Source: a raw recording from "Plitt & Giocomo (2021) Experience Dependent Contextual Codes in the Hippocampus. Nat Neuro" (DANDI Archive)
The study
The authors image hippocampal CA1 in head-fixed mice running virtual linear tracks whose appearance is blended between two extremes (morph 0 and 1), and ask how prior experience shapes the representation of position and context. Rare morph mice trained largely on the extremes; frequent morph mice saw all blends equally often.

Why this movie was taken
One of many recordings in the collection, not chosen for what it shows. Awake male frequent morph mouse F1 (CaMKII-cre); two-photon imaging of GCaMP6f in excitatory neurons of the CA1 pyramidal layer (brighter when calcium rises). Left: fluorescence. Right: same field, rise above each pixel's clip median divided by local noise; fine speckle is noise, and decreases or steady activity are not shown. 140 frames, 0 to 44.95 s, about 0.32 s apart; each averages 5 raw frames, with 2x2 binning, rigid alignment and smoothing over neighbouring frames, so brief events are blurred. No scale; orientation may be rotated or mirrored. Lap 43 (morph 0.5) 2.8-20.4 s; lap 44 (morph 0) 23.5-38.2 s; reward 11.6 s (323 cm). Licking 8.8-15.7 and 31.6-33.0 s. Running is slow or stopped about 10-16 s.

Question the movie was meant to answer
Which cells, if any, become active, when, and does this relate to track position, track appearance, running or reward?

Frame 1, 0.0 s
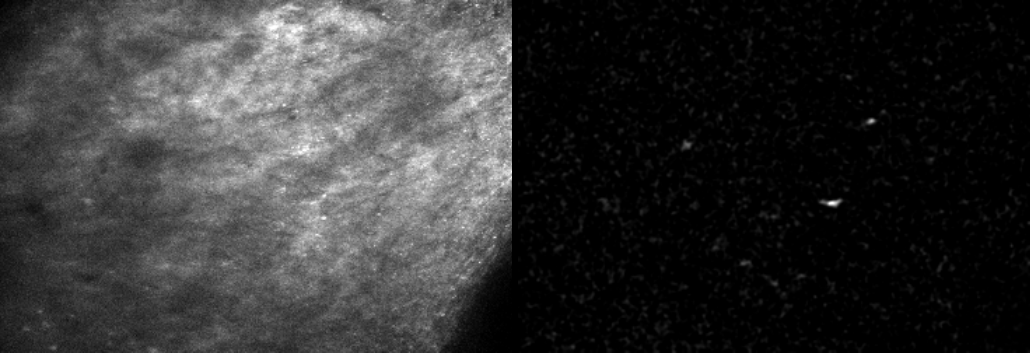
CA1 pyramidal neurons lie packed in a thin layer, where they combine input from CA3 with input from entorhinal cortex while local interneurons keep most of them quiet. In other recordings, a small subset fires in bursts at particular places as an animal runs (place cells), and a changed environment can recruit a different subset or shift its firing, which is called remapping. Each burst lets calcium into the cell and GCaMP6f brightens, rising within about a tenth of a second and fading over several tenths or longer, so the signal outlasts the spikes. The coming laps, one on an intermediate track and one at the morph 0 extreme, test whether activity follows position, appearance, running or reward.

Lap 43 has not yet begun, and the network is sparsely active. GCaMP6f fills the layer with a dense, diffuse glow from overlapping somata and neuropil, yet only one compact source is clearly above its own baseline, with a second weaker one nearby and a few faint candidates, including two in the close-up. These are probably single pyramidal cells, or parts of them, carrying calcium from recent bursts. A single moment between laps cannot tie them to a place or context.

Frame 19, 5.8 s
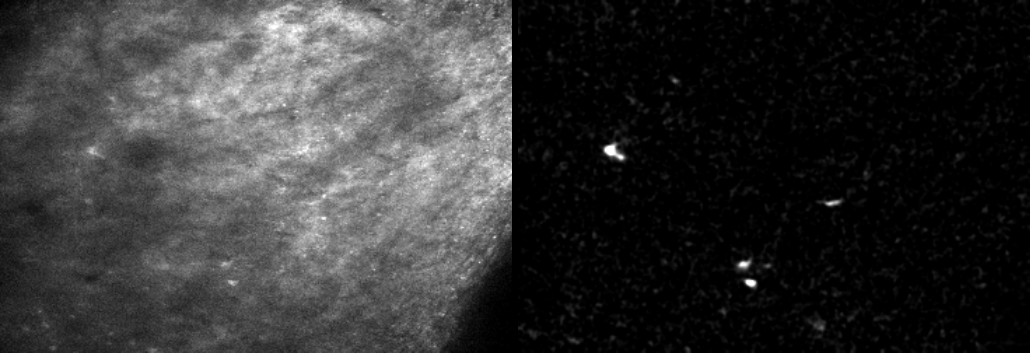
The network passes activity from one small group of cells to another across the start of lap 43. Before the lap, one cell brightens at about 1 s and fades by 2.9 s. By 1.9 s several neighbours clustered lower in the field are already active, and some stay bright past lap onset at 2.8 s, while two cells higher in the layer, each with a thin process, fire in turn at about 2.6 and 3.2 s. One of the lower cells peaks near 3.6 s and is undetectable at 4.9 s. A source at almost the same place lights up at 5.8 s, but its outline differs, so it may be an overlapping neighbour rather than a second burst. Another nearby is bright at 4.9 s and gone by 5.8 s, when a cell beside the earliest one lights up strongly.

Staggered bursts in different cells fit place-cell firing as the mouse advances, but activity spanning the lap boundary shows that some of it is not bound to this track. The source from 0.0 s also returns weakly, with the mouse now about 128 cm along, so it is not tied to the gap either. All this precedes licking and reward, so reward delivery cannot be the trigger; one pass cannot separate position from appearance, running or chance firing.

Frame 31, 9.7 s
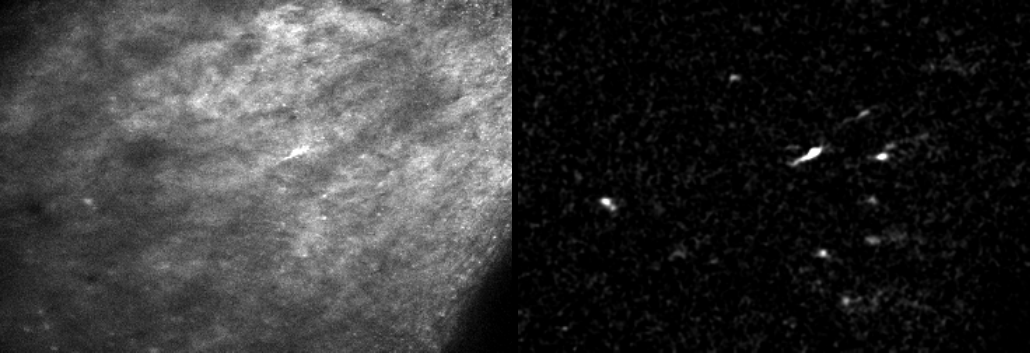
The active set turns over almost completely as the mouse nears the reward zone. The cell that lit up strongly at 5.8 s and a lower one are still clear at 6.5 s, and the earlier cells fade only by about 7.1 s, leaving a near-silent network, probably as calcium is cleared after their bursts end. By 7.8 s new sources scattered across the layer are active, including an elongated one beside the streak seen at 5.8 s, which returns weakly. Another cell peaks near 8.4 s as that elongated source fades, a cell higher in the layer is bright from 8.1 to 9.4 s, then nearly gone by 9.7 s, and a distant pair of touching spots comes on at 8.4 s and stays on.

The bursts that start by 8.4 s precede licking at 8.8 s, so licking cannot have triggered them. A soma with a tapering process, probably a dendrite, is strong at 9.1 and 9.7 s, and a neighbour joins at 9.7 s. Its timing, with the mouse about 255-300 cm along, fits a field near the reward zone, but anticipatory licking and approaching slowdown fit too. The faintest signals at 9.7 s accompany stronger background speckle and are uncertain.

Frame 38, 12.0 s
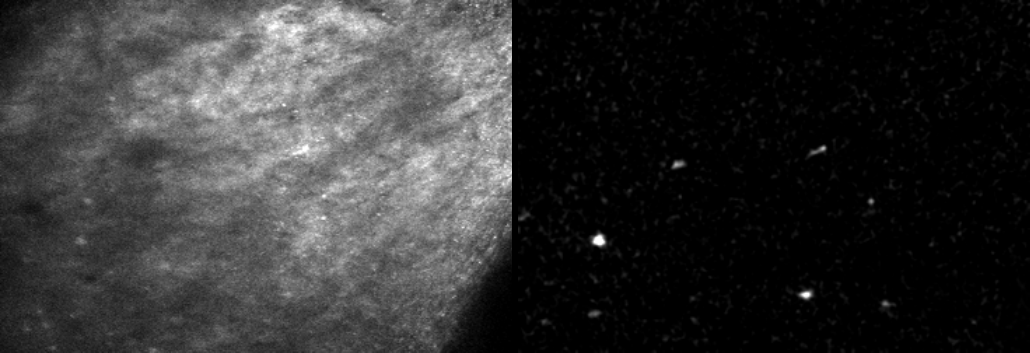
The active group swells as the mouse slows, then largely falls silent before reward. Around the soma with the process, several cells brighten at 10.0 s, and by 10.3 s about seven are bright together. By 11.0 s most have faded, probably as calcium is cleared after their bursts. Their staggered onsets argue against one brief synchronous burst, though slow sampling could hide ripple-related firing.

A lower cell appears at 11.0 s and is strong by 11.3 s, so reward at 11.6 s cannot have triggered it. Another, far across the layer, emerges at 11.6 s and is bright at 12.0 s. That timing allows a reward response, but it is a single event. With the mouse slow or stopped, this turnover probably owes less to changing position than to slowing, licking or reward anticipation. The soma fades only slowly, while an adjacent spot, perhaps its dendrite or another cell, stays visible to 12.0 s, suggesting continued firing there.

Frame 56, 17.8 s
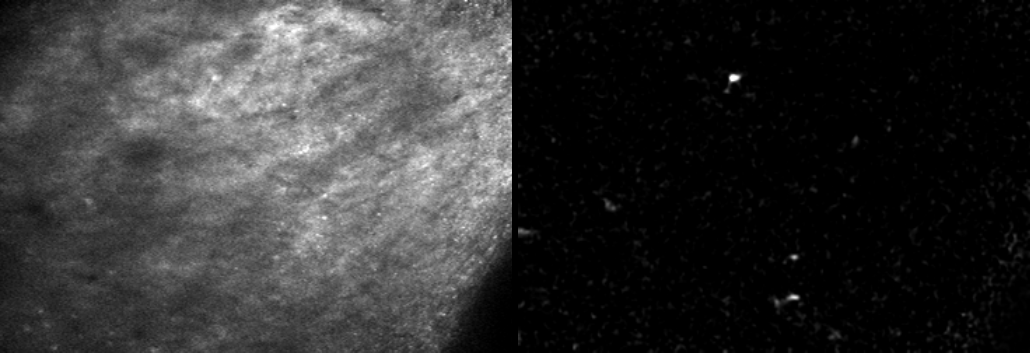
The network falls nearly silent while the mouse stands near 323 cm, then recruits cells as running resumes. The cell that emerged around reward dims through 12.9 s and is barely visible at 13.9 s; another cell flashes at 12.9 s, and an elongated source, perhaps a dendrite, peaks at 13.9 s. By 14.9 s almost nothing remains although licking continues to 15.7 s, so licking alone does not sustain this activity; the whole layer glows about 2% less then, but no cell stands out from its own surroundings either.

At 15.8 s the lower cell active before reward returns, around when running resumes. It had faded by about 13.6 s while the mouse stayed at almost the same spot (323-325 cm), so location alone does not drive it; location combined with movement, or preparation to run, fits better. By 17.1 s three closely spaced neighbouring sources are bright together amid a diffuse haze, probably neuropil or out-of-focus processes, and a distant cell higher in the layer is already strong, outlasting them at 17.8 s. This is the cell active at 8.1-9.7 s, about 220-290 cm along; it now fires at about 355-390 cm. It therefore does not mark one place on this lap: it may have two fields, as CA1 cells can in large spaces [PMC3137630], or follow running.

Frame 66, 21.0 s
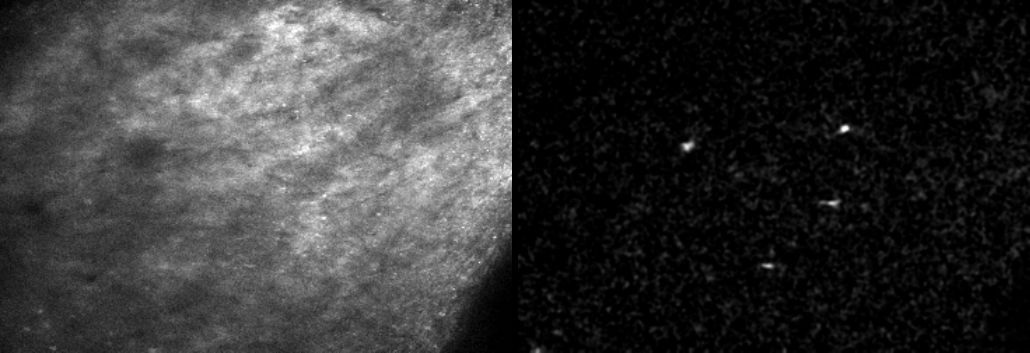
CA1 passes activity through successive small groups of pyramidal cells as the mouse finishes lap 43. As the higher cell active at 17.8 s fades, four other sources are bright by 18.4 s, and by 19.4 s only one of them remains, faintly. A lower cell, barely detectable at 18.8 s, is then the strongest source within the layer. By 20.0 s it has dimmed while a new group is active, including a soma trailing a thin process, probably a dendrite, and two elongated sources that could be tilted somata or dendrites.

Turnover within about a second fits short bursts followed by calcium clearance, and the ordered handover would fit fields tiling the end of the track. Not all of these cells mark only that stretch: one of the four at 18.4 s also fired at 8.4 s, about 240 cm along, and the brighter elongated source at 20.0 s is the one seen weakly at 0.0 s and again near 128 cm. Several fields per cell, running or unrelated bursts would explain such returns. The sequence comes well after reward and licking, so neither is an immediate trigger. After the lap ends at 20.4 s, most of the last group weakens and another cell lights up at 21.0 s, between laps, so it may reflect the transition or a spontaneous burst.

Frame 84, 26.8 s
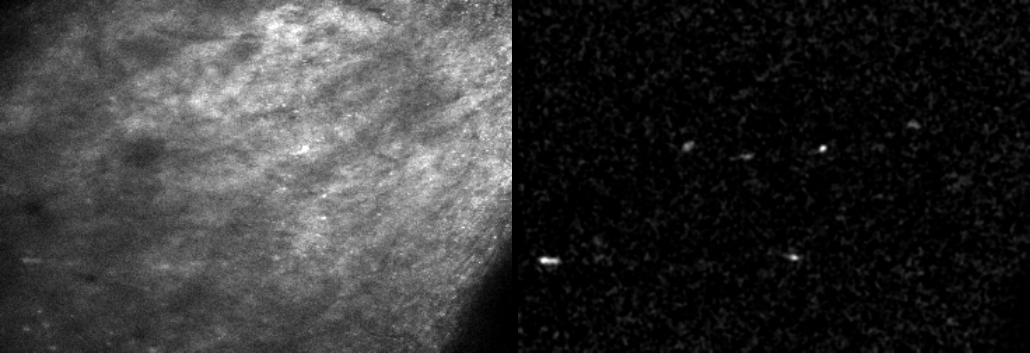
CA1 recruits a large group of cells just before lap 44, then carries a smaller, changing set onto the morph 0 track. The cells active at 21.0 s fall silent by 22.0 s, but the next group builds from 22.3 s, reaches about eight bright sources at 23.0 s and is nearly gone by 23.9 s. This group precedes lap onset at 23.5 s, so the new track's position code cannot explain it; the transition or a spontaneous population burst could. A ripple seems less likely, since ripples belong mainly to rest and the mouse averages about 18 cm/s from 22 to 24 s, but a brief pause cannot be excluded.

One source near the edge of the layer is faint at 23.9 s, strong at 24.3-25.2 s, weaker near 26 s and strong again by 26.8 s, so it probably fires repeatedly while others turn over. Its two rises, about 30 and 85 cm along, suit firing early on the track, but running or appearance would fit too. An elongated source active at 24.9 s vanishes and returns weakly at 26.8 s. A cell seen at 21.0 s, between laps, also reactivates, arguing against a single-place trigger. No licking or reward occurs here, so neither is an immediate trigger.

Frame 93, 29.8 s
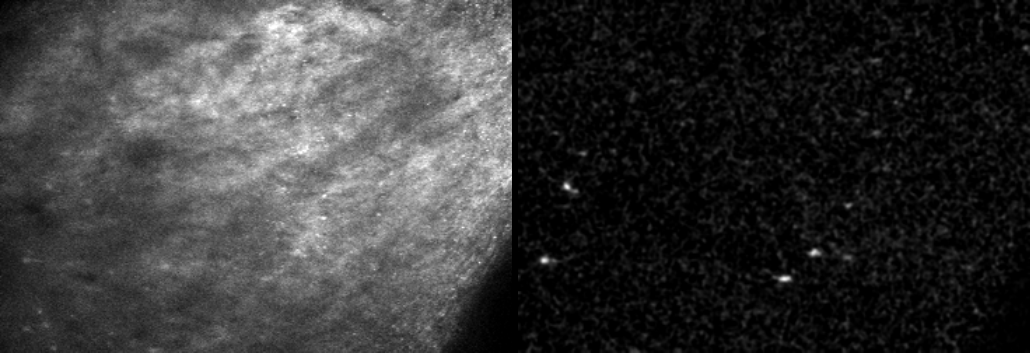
CA1 hands activity to a new set of cells midway through lap 44, after a brief lull. At 27.2 s the cell first seen at 21.0 s reaches its peak while another source active at 26.8 s fades; the lower elongated source stays strong, then is almost undetectable by 27.8 s. Only faint signals remain there, probably as calcium is cleared after the bursts. A different cell emerges at 28.5 s, is strong at 28.8 and 29.1 s, and is nearly gone at 29.8 s. A neighbour joins at 29.1 s and persists, while two others are bright by 29.8 s.

These staggered bursts fit successive place fields, and they precede licking at 31.6 s, so licking cannot trigger them, though running or reward anticipation could contribute. Place is not the whole account: the lower elongated source, now active about 95 cm along, also fired on lap 43 at about 340-370 cm. The source near the layer's edge weakens to barely detectable by 28.8 s, then brightens again at 29.4-29.8 s, near 170 cm, probably from renewed firing; this weakens the earlier suggestion of a single field early on the track. With one morph 0 lap, appearance cannot be separated from position.

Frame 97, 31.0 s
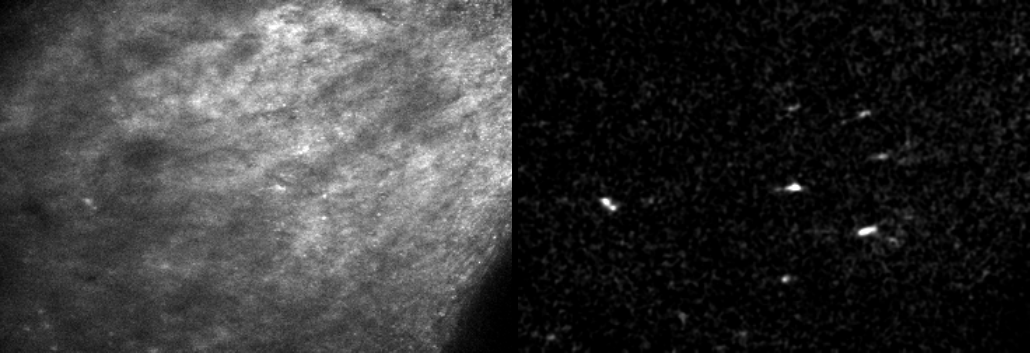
CA1 drops to a single clearly active source, then recruits a new, widely scattered group shortly before the mouse licks. The other cells bright at 29.8 s weaken by 30.1 s and are undetectable or nearly so at 30.4 s, probably as calcium is cleared. One lower cell instead peaks near 30.1 s and dims slowly through 31.0 s, suggesting a longer burst.

At 30.7 s three new sources appear weakly: a cell with a faint process, an elongated source that may be a tilted soma or dendrite, and a distant pair of touching spots, either neighbouring cells or one cell and its dendrite. All three are strong at 31.0 s, when weaker sources higher in the layer join them. The distant pair and two of the joining cells were also active as the mouse approached reward on lap 43 (8.4-10.7 s), about 240-310 cm along; they now return at about 210-265 cm. This partial return across two track appearances fits a shared place or approach signal, though the positions overlap only loosely. Their nearly shared onset suggests common drive more than a one-by-one handover, though frame smoothing blurs the order. Licking begins only at 31.6 s, so it cannot trigger them; position, running or reward anticipation could.

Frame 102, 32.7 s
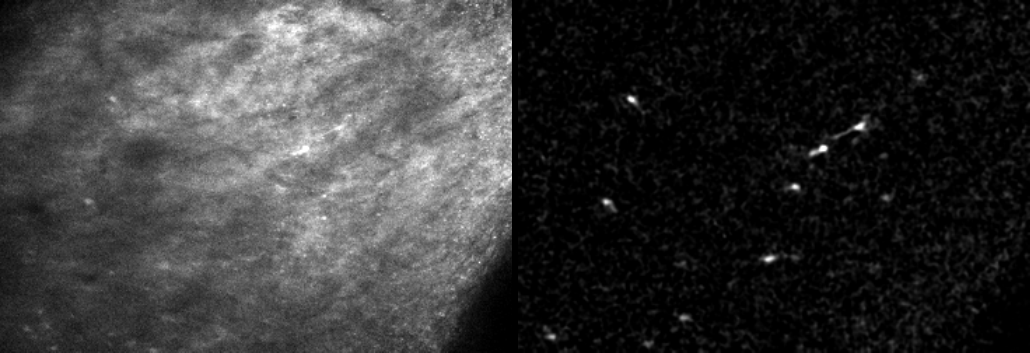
CA1 keeps replacing its active cells as the mouse licks, without falling silent. Of the three sources that came on together, the elongated one fades from 31.7 s and is lost by 32.3 s, while the cell with the process and the distant pair dim but persist. Their different durations suggest the cells fire for different lengths of time after a possibly shared onset. Two lower cells are bright at 31.4 s, just before licking starts at 31.6 s, and another flashes at 31.7 s.

A third group builds during licking. A source appears at 32.0 s and strengthens, at the site of the spot that outlasted the soma with the process on lap 43 (11.3-12.0 s), and by 32.7 s a neighbour with a thin process, probably a dendrite, is strong beside it. The lag of several tenths of a second is too long for a spike spreading through one neuron, so these are probably two cells, or separately driven compartments. Two distant cells also brighten.

No reward is delivered here and the mouse keeps running at about 30 cm/s, so this turnover needs neither reward nor a stop. The recurring source fired at about 310-323 cm before and at about 270-300 cm now; position, licking and reward expectation remain possible drivers.

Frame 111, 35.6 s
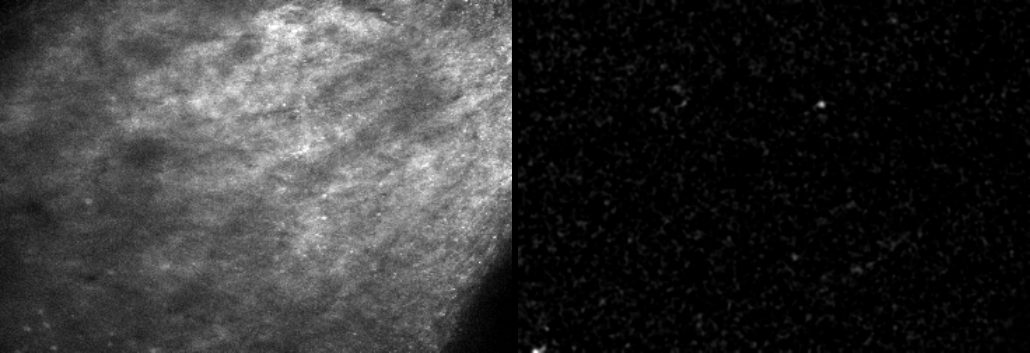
CA1 replaces the group active during licking with a smaller one, which then falls nearly silent while lap 44 is still under way. The two aligned cells stay strong at 33.0 s, as licking ends, but are barely detectable by 33.6 s, probably as calcium is cleared after their bursts. A lower cell emerges at 33.0 s and is strong from 33.3 to 34.6 s. A faint ring at 33.6 s, as expected when GCaMP6f fills the cytoplasm but not the nucleus, becomes a strong cell by 34.3 s, when a source also lights up next to the soma with the process. That source fired alone at 8.4 and 18.4 s, so it is a separate neighbour.

These three dim together by 34.9 s and are essentially gone at 35.6 s, leaving a small new source and one at the field's edge. Two of them strengthen after licking stops, so ongoing licking does not sustain them. The lower cell also fired on lap 43 at about 340-370 cm, close to its 285-340 cm now, as a place field near the reward zone would; but it fired early on lap 44 as well, near 95 cm. The mouse runs steadily at about 30 cm/s through the lull, so sparse activity does not require a stop.

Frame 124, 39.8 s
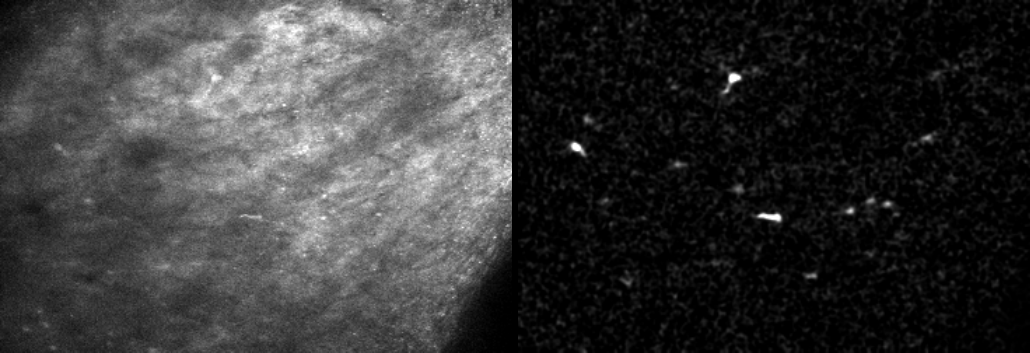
CA1 emerges from the lull and recruits its largest simultaneous set of the clip, about fifteen sources at 37.2 s, near the end of lap 44, then hands activity to another set as the track ends. A soma showing only a faint partial ring at 35.6 s is strong from 36.2 to 38.2 s; its dark centre fits GCaMP6f excluded from the nucleus, and its persistence suggests sustained or repeated firing. By 36.9 s a higher cell brightens along with thin processes on both sides, probably dendrites filled with calcium by a strong burst. The processes fade before the soma, as expected if thin branches clear calcium faster, though weaker signal sinking into noise fits too.

Two more cells peak near 37.5 s, and most of this group is gone by 38.5 s. A lower cell and a far-side cell, the latter also active around 1 s before lap 43, are already strong at 37.8 s, just before the lap ends at 38.2 s, and both outlast it, so the end of the track did not start them. An elongated source then becomes strong by 38.8 s, and a soma with a short process, the one active at 8.1-9.7 and 17.1-18.4 s, joins by 39.5 s. Late-track place fields fit the first group; the second may reflect the track's end, running or spontaneous bursts. Neither follows licking or reward closely.

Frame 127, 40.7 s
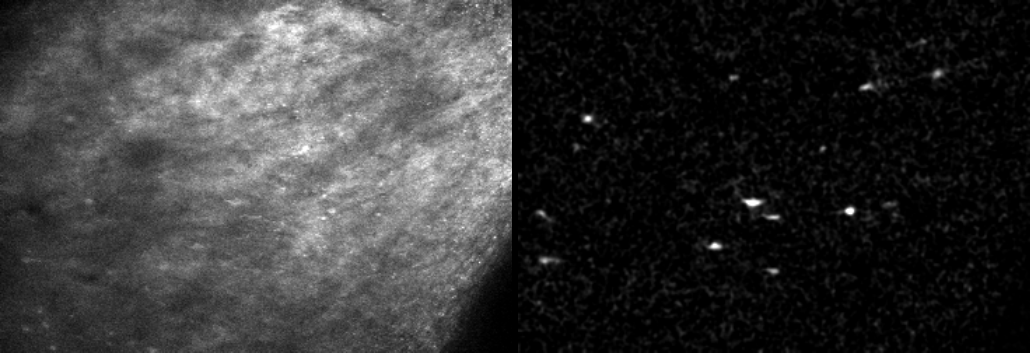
CA1 swaps one active set for another about two seconds after lap 44 ends, in a gap with no listed lap, licking or reward. The soma with a process, a cell near the layer's far side and the elongated source all dim over several tenths of a second, as expected for calcium clearance once bursts end. The process is lost by 40.4 s while its soma stays bright, the same order seen in the earlier cell, though noise could again hide the weaker branch.

Replacement is staggered: a cell beside the fading far-side cell and another deeper in the field strengthen by 40.1 s and persist. Two lower sources, one beside the elongated source, emerge at 40.4 s and are strong by 40.7 s, when several weaker ones join. Neighbours rising as others fall suggest separately driven cells.

The gap before lap 44 also recruited many cells, so transitions may engage CA1, but running or spontaneous bursts remain possible.

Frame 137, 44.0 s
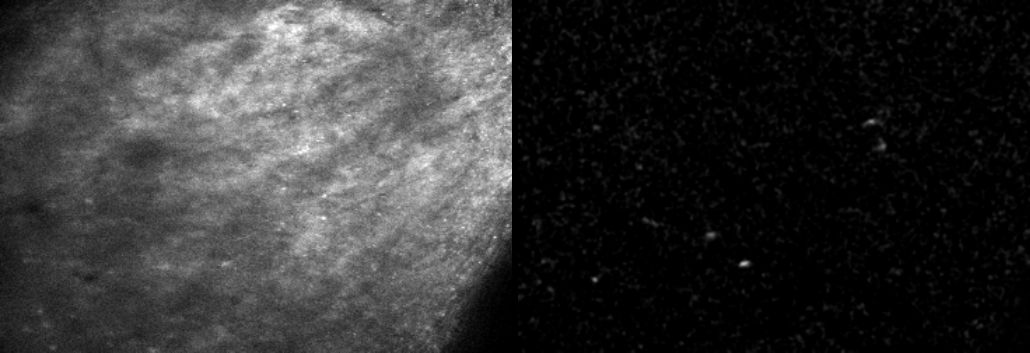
CA1 sinks toward silence in the gap after lap 44, but one cell first produces an unusually strong, long calcium event. Undetectable at 40.7 s, this lower source is intense by 41.4 s, standing out even in the plain fluorescence. It stays bright to 43.3 s and is dim by 44.0 s, so it probably fired a large burst or several, with GCaMP6f decay stretching the tail.

Around it, cells drop out at different times. A higher cell peaks at 41.4-41.7 s with faint thin processes, probably dendrites, and is lost by 43.0 s. The central elongated source is gone by 42.4 s, while a compact neighbour declines slowly until after 43.3 s. Recruitment continues but shrinks: a cell near the field's edge peaks around 41.7-42.4 s, a small source follows at 42.4 s, and by 44.0 s only weak signals remain.

With no listed lap, licking or reward, none of these sustains the activity. The burst of recruitment after the track is therefore temporary; running or spontaneous firing could explain it.

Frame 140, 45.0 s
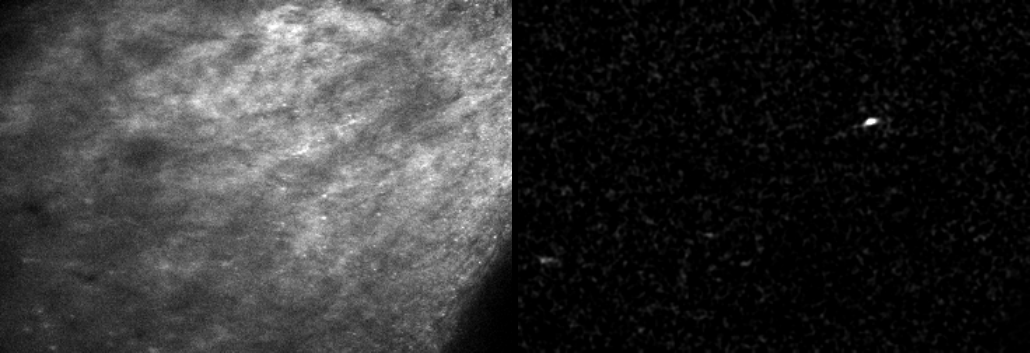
CA1 does not fall fully silent: one cell takes over as the remnants of the post-lap group fade. Faint at 44.0 s, this higher cell is strong by 44.3 s and intense by 44.6 s, with a thin process, probably a dendrite, showing on one side. A rise this fast fits a burst, but the clip ends before its decay; smoothing makes the last two frames nearly alike, so persistence to 45.0 s is weak evidence of continued firing. A spot beside it fades as it brightens, so the two are probably separate cells.

The long-event cell and its neighbour sink almost to background by 44.6 s, as expected for calcium clearance. A weak source at the far edge is uncertain.

Nearly seven seconds after lap 44, with no listed licking or reward, this cell needs neither. Across the clip, small groups turn over on and off the track; one lap per appearance cannot separate position, context and running.

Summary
CA1 pyramidal cells fire in sparse bursts, while inhibition probably keeps most neighbours quiet; GCaMP6f reports each burst as a rise in calcium that outlasts the spikes. Throughout the clip, small groups replaced one another within about a second or two. On lap 43, cells handed over activity from 2.8 s, nearly stopped at 7.1 s, then swelled to about seven together at 10.3 s as the mouse slowed. One cell emerged around reward (11.6-12.0 s), the network fell almost silent by 14.6-15.2 s while the mouse stood still, and new cells joined as running resumed (16.8-20.0 s). About eight sources lit up at 23.0 s, just before lap 44. Lap 44 brought further turnover, including cells active before and during licking (31.0-33.0 s), a lull at 35.6 s despite steady running, and the largest set, about fifteen sources, at 37.2 s. After that lap, recruitment continued, with one long calcium event from 41.4 to 43.3 s and a different cell intense at 44.6-45.0 s. Calcium clearance probably explains the fading; what drives each burst remains unknown.

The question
Partly. The movie shows which sources became active and when: for example, a higher cell at 17.8 s, scattered cells at 29.8 s, a soma with a process beside an elongated source at 39.8 s, and one cell at 45.0 s. Position has only weak support. A few sources active on the approach to reward on lap 43 (about 240-320 cm) returned on the approach on lap 44 (about 210-300 cm), but only about one in ten of the sources seen on either lap appeared on both, and several fired at two widely separated positions. The low overlap does not show remapping by appearance: two laps of one unchanged track in another mouse overlapped just as little. Running is not enough either. The quietest two seconds came with the mouse nearly stopped (14-16 s), yet across the clip the number of active sources barely followed speed (correlation about 0.2), whereas it followed speed closely in another mouse's recording (about 0.9). Groups at 23.0 and 39.8 s show that activity does not require being on a listed lap. Bursts before 11.6 s cannot be reward responses, and the cell emerging around reward is a single coincidence. With one lap per appearance and different behaviour on each, these factors cannot be separated.

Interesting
1. The higher cell of 17.8 s fired three times: at 8.1-9.7 s (about 220-290 cm on lap 43), at 17.1-18.4 s (about 355-390 cm) and at 39.5-40.7 s, after lap 44. I am nearly sure it is one cell, since its shape matches each time, but unsure of the cause. It was silent on lap 44 itself, so running alone is a poor explanation; two fields on the morph 0.5 track plus off-track firing would fit. Matching its activity to speed and position over many laps of each appearance would test this.

2. A weak source at 0.0 s and the intense cell at 45.0 s share a site, and a far-side cell fired at about 1 s and again at 37.8-40.4 s. These could be cells preferring the gaps or the track's end, or chance; confidence in identity is high, in meaning low. Comparing their event rates on laps and in gaps across the session would help.

3. About eight sources were bright together at 23.0 s, before lap 44. They could reflect a transition signal. A ripple-associated burst is less likely, because the mouse averaged about 18 cm/s then and ripples belong mainly to rest. I am confident in the grouping, not the cause. Faster imaging with local field recording would detect ripples, and repeated gaps would show whether the group recurs.

